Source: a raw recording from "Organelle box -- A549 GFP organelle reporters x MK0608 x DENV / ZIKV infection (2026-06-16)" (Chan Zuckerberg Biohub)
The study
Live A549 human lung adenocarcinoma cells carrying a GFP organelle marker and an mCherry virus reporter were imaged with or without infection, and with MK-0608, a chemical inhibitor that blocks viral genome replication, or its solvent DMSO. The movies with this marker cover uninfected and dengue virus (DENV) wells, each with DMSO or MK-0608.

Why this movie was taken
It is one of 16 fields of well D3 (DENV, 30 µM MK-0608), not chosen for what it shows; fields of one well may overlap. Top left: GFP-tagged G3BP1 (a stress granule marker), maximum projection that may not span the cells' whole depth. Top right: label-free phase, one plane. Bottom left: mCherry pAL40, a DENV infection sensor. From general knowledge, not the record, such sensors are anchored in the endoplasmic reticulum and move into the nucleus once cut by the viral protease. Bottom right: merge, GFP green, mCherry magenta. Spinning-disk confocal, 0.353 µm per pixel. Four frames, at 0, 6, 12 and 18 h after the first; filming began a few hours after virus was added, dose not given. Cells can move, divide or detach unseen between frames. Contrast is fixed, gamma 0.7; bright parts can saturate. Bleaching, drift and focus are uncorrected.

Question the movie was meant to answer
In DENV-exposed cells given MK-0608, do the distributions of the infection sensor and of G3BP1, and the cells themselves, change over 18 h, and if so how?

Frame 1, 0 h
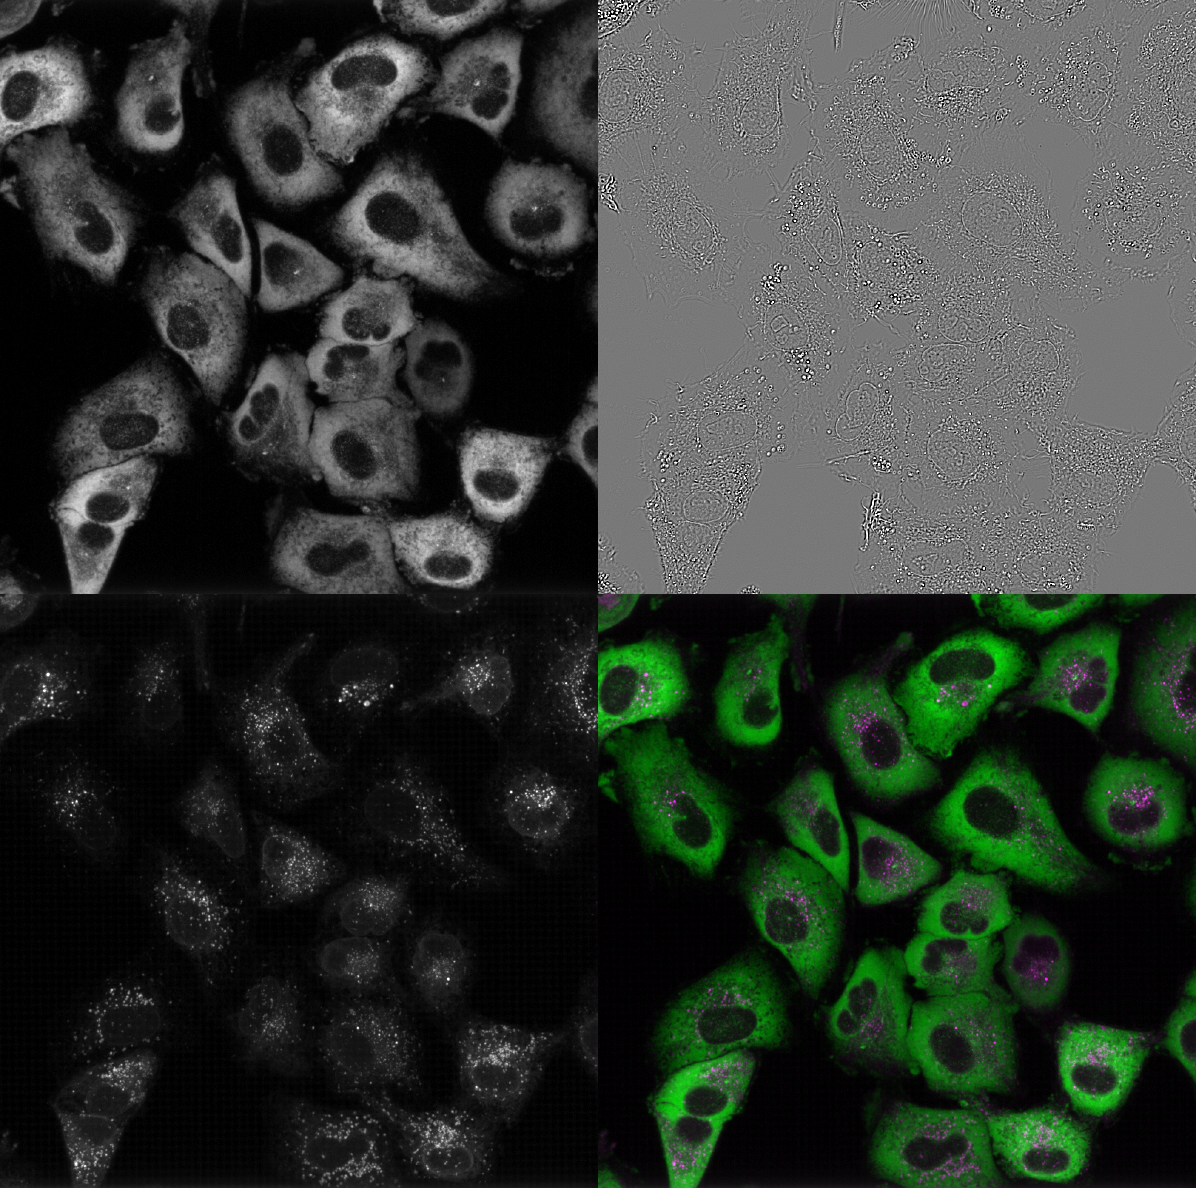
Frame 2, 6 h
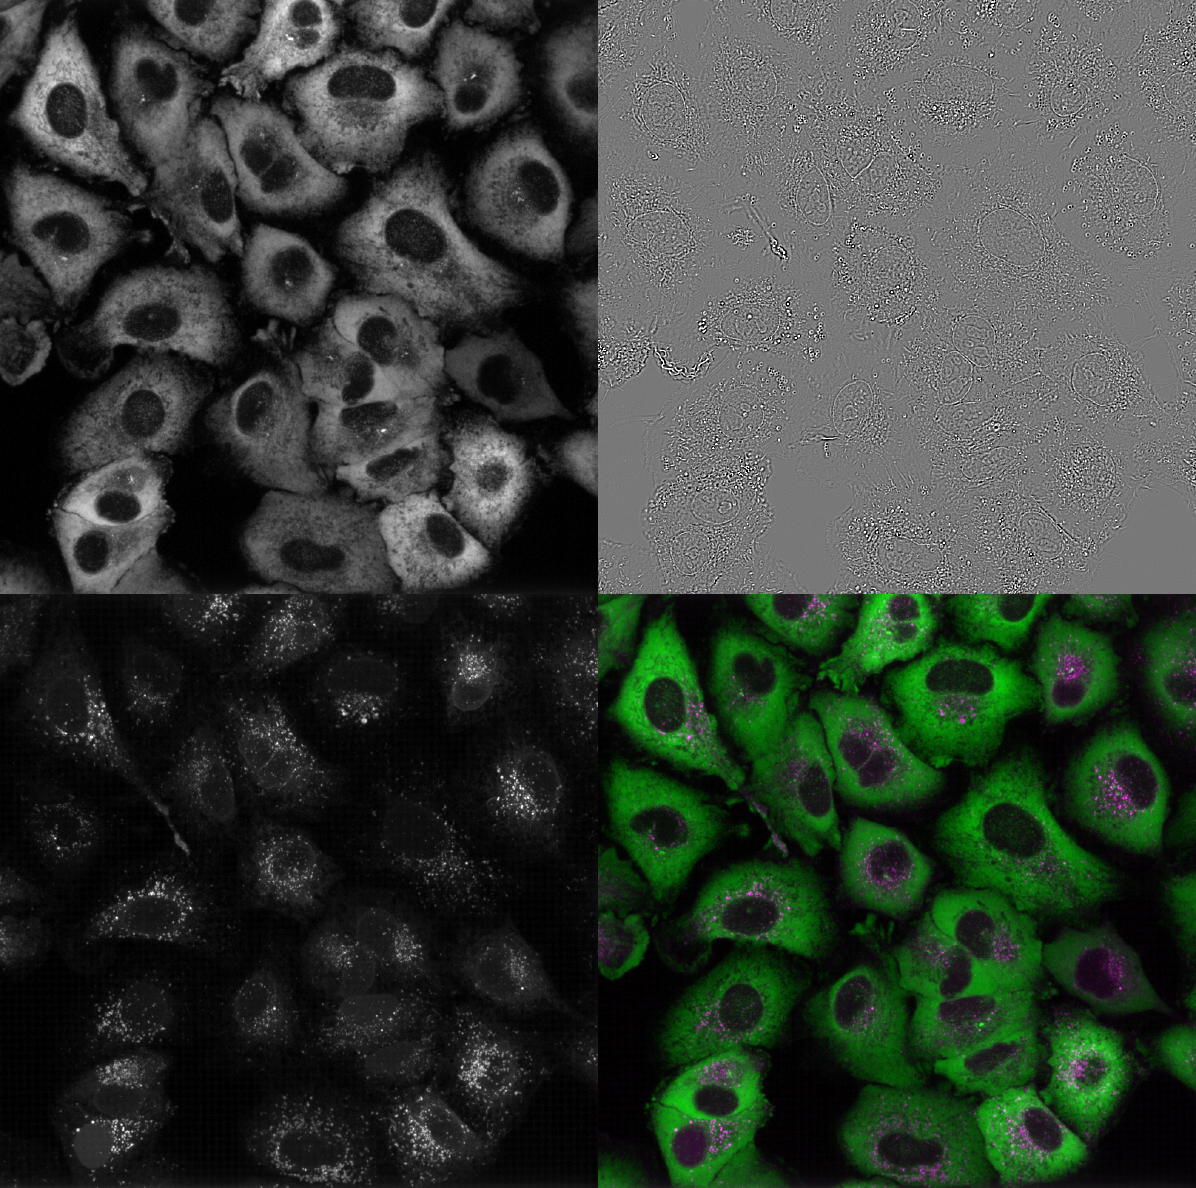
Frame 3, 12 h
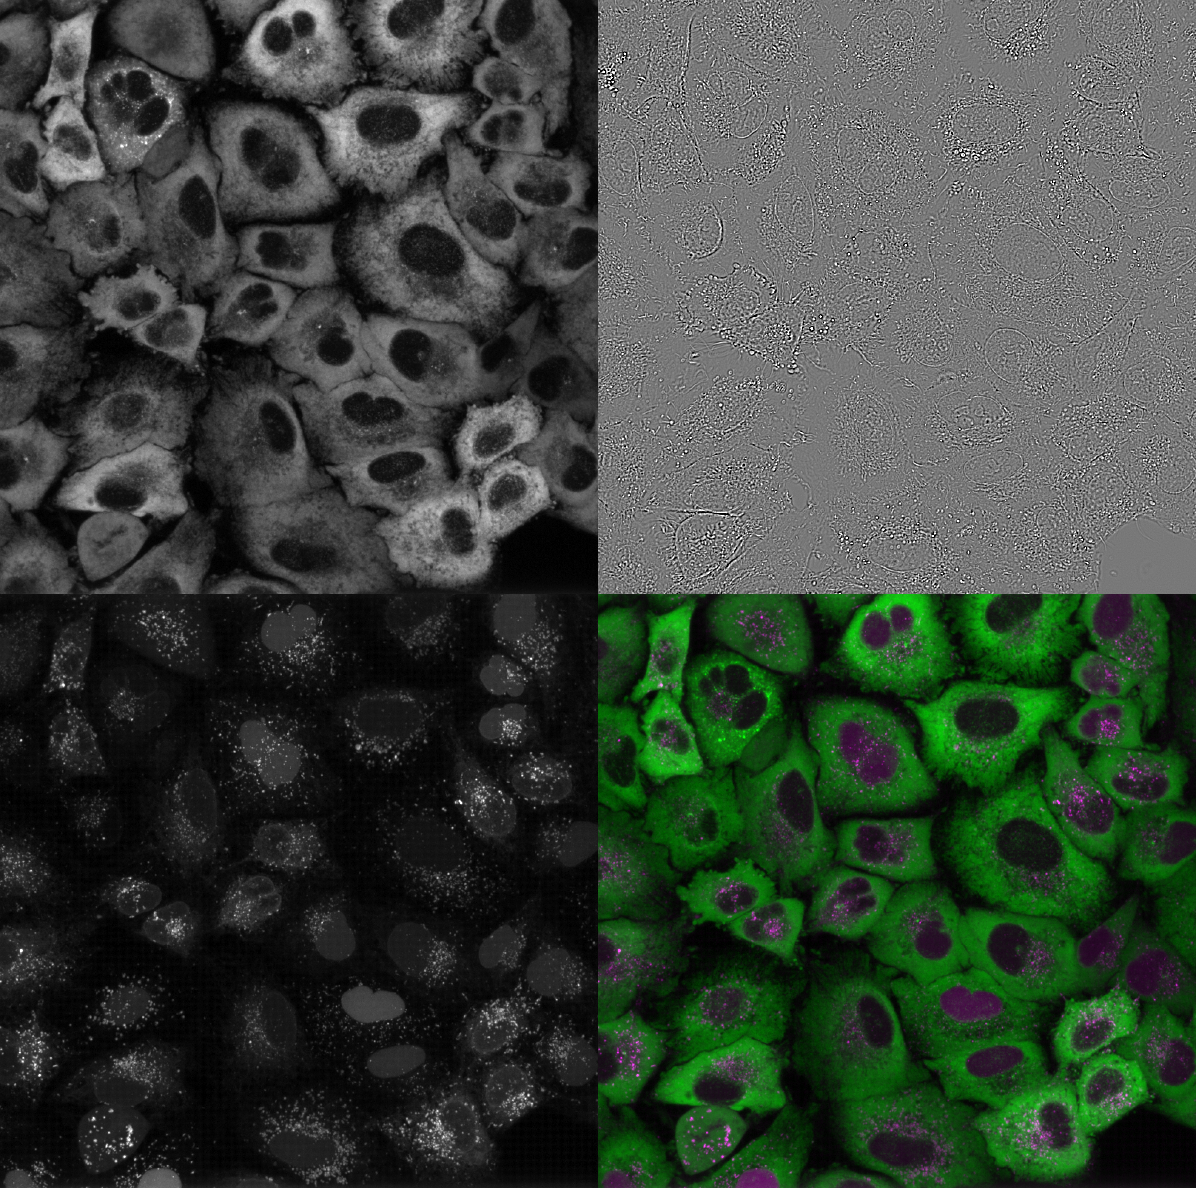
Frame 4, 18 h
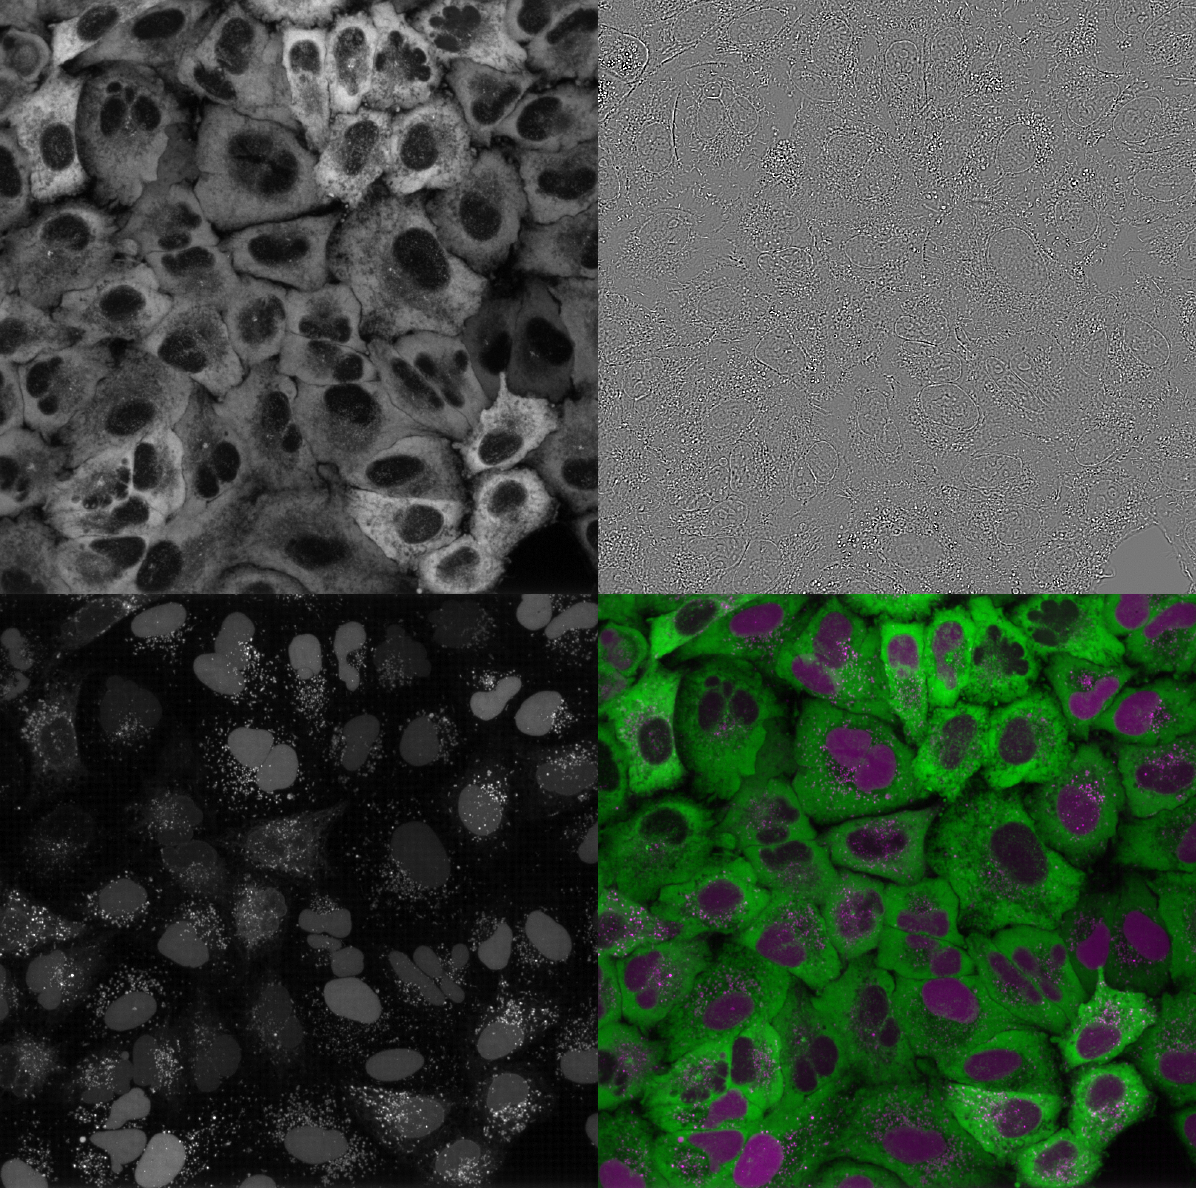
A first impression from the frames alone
A transient G3BP1 granule episode in a single multinucleate cell, followed by weak sensor release. Frames: at 12 h this cell alone holds many small cytoplasmic G3BP1 foci while its nuclei are nearly free of sensor. At 18 h the foci have largely gone, its G3BP1 is more diffuse and dimmer, and the nuclei hold weak, even mCherry. Known: dengue tends to suppress stress granules, and G3BP1 condenses when translation initiation stops. Inference: a short stress response may come before, or hold back, viral translation in this cell, and the granules may dissolve as viral protein builds up. The order foci first, sensor later is the unusual part. One cell at 6 h spacing cannot separate this from an unrelated stress.

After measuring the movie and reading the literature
Brief stress-like granules in scattered dengue-exposed cells
One dengue-exposed cell held many G3BP1 specks at 12 h that were mostly gone at 18 h, when a little infection sensor had entered its nuclei, but in four of six such cells checked the specks were seen together with clear sensor release, so the order is not a rule.

What cannot be tested comes first: no stress-granule, dsRNA or eIF2alpha marker, no minute-scale tracking and no replicate wells. The test that could be run, automatic spot counts in infected against uninfected fields, did not separate them: an uninfected field gave an 11-spot cluster, as large as the biggest piece of the main cell. The condition contrast below is by eye and not blinded.

The observation itself holds for one cell. At 12 h a multinucleate cell in the upper left carries dozens of G3BP1 foci; no other cell in the field does. At 18 h a cell at the same place, with a similar nuclear set and the same dim patch beside it, has lost them apart from fine specks. Its nuclei rise from 4.5-6.7 to 7.2-10.3 grey levels in the sensor channel, while filled neighbours read 41-50. Release is real but slight, in a cell already dim in that channel. G3BP1 dimmed only in parts of the cytoplasm. Identity is likely, not proven, and a projection that misses part of the depth could have hidden some granules at 18 h.

By eye, foci-rich cells occur in all four dengue fields viewed, three with MK-0608 and one with vehicle, and in neither of two uninfected fields. Uninfected multinucleate cells lack such foci, and some foci-rich cells have one nucleus, so multinucleation alone is a poor explanation.

Foci first, sensor later is not a rule. Of six foci-rich cells read for sensor, two had foci with low or not clearly filled nuclei: the main cell, and one in D_3_6 whose nucleus then hardly rose (about 19-20 to 21-22) and whose identity is uncertain. The other four had clearly filled nuclei when foci were seen. Two of these, followed back by position, gained foci and sensor within the same 6 h gap, so their order is unknown. That foci hold back viral translation, or dissolve as viral protein builds up, is untested; low sensor expression, late infection or the drug explain the weak signal equally well.

My best reading is sporadic stress-granule-like condensation in a few dengue-exposed cells (about 0.55), with RNase L or dsRNA-type bodies and virus-unrelated stress as rivals. This is close to print: 'few sporadically oscillating' granules were noted in dengue-infected Huh7 cells (PMC5225315), and VCP-NPL4 is proposed to dissolve flavivirus granules as viral protein appears (PMC8857493). The record has no paper. What is left as new is the pairing with a protease sensor in live A549 cells, in too few cells and at too coarse a time step to order events.

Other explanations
1. RNase L-dependent or dsRNA-induced G3BP1 bodies, about 0.2. For: the main cell's foci are many and small; an abstract (PMC13426940) separates such bodies from stress granules. Against: D_3_6 and D_3_10 cells have coarse foci. No marker decides.
2. Stress unrelated to virus, including failed division or GFP-G3BP1 level, about 0.2. For: multinucleate cell; single wells; counts do not separate conditions; only two uninfected fields. Against: multinucleate cells without foci occur in uninfected fields, and other foci-rich cells have one nucleus.
3. A different cell at 18 h, about 0.1-0.15 (separate from the cause). For: 6 h gap. Against: matching nuclei and dim patch.
4. Projection, focus or display artefact, under 0.05 for the foci, about 0.1 for their loss. A maximum projection that misses part of the depth could hide granules at 18 h; nuclei and cytoplasm look sharp at both times. Projection can also lay sensor puncta over nuclei. Fixed contrast and gamma cannot make foci in one cell only.
5. Foci hold back viral translation, about 0.05. Low sensor expression, late infection or MK-0608 explain the weak signal as well.

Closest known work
PMC5225315 (opened, passages), nearest: DENV in Huh7 suppresses stress granules; it cites that group's earlier work for 'few sporadically oscillating SGs' in DENV-infected Huh7, although no SGs were detectable there by eIF3B. Same: rare, transient granules. Differs: cell line, no protease sensor, no MK-0608. The cited 2012 oscillation paper (PMC3873964) was not opened.
PMC8857493 (opened, passages): JEV and DENV promote stress granules when VCP is inhibited; with JEV and inhibitor SGs rise 6-10 h after infection, when viral protein is detected; VCP-NPL4 recruited by NS4B is proposed to dissolve them. Differs: fixed cells, inhibitor.
Abstracts from search only, not opened: PMC8177694, PMC9388085, PMC7307175, PMC13426940, PMC4081823 (RNase L, dsRNA foci, G3BP1); PMC9640912 (live DENV protease-cleaved reporter).
Left as new: only the pairing of G3BP1 foci with a protease sensor in live A549 cells under MK-0608, in a handful of cells.

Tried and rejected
Six versions of an automatic spot detector (long outputs of 19, 20 and 28 were cut off) failed to separate conditions. They fired on perinuclear specks, edges and debris. Results against the reading: uninfected A_3_8 gives an 11-spot cluster at 12 h at the middle setting and 6 at the strict one, similar to the main cell's largest split cluster (11 and 8); uninfected A_3_8 at 18 h has 154 spots, about as many as main at 12 h (146) or D_3_10 at 18 h (151); D_3_10 at 0 h, with no foci-rich cell by eye, gives a 17-spot cluster, above its visible 18 h cell (15). The infected/uninfected contrast therefore rests on the eye.
The 'filled nuclei' medians of a check use a threshold (12) low enough to include uncut nuclei, so they are not used here as a reference.
No cell segmentation, tracking or per-cell statistics were done.

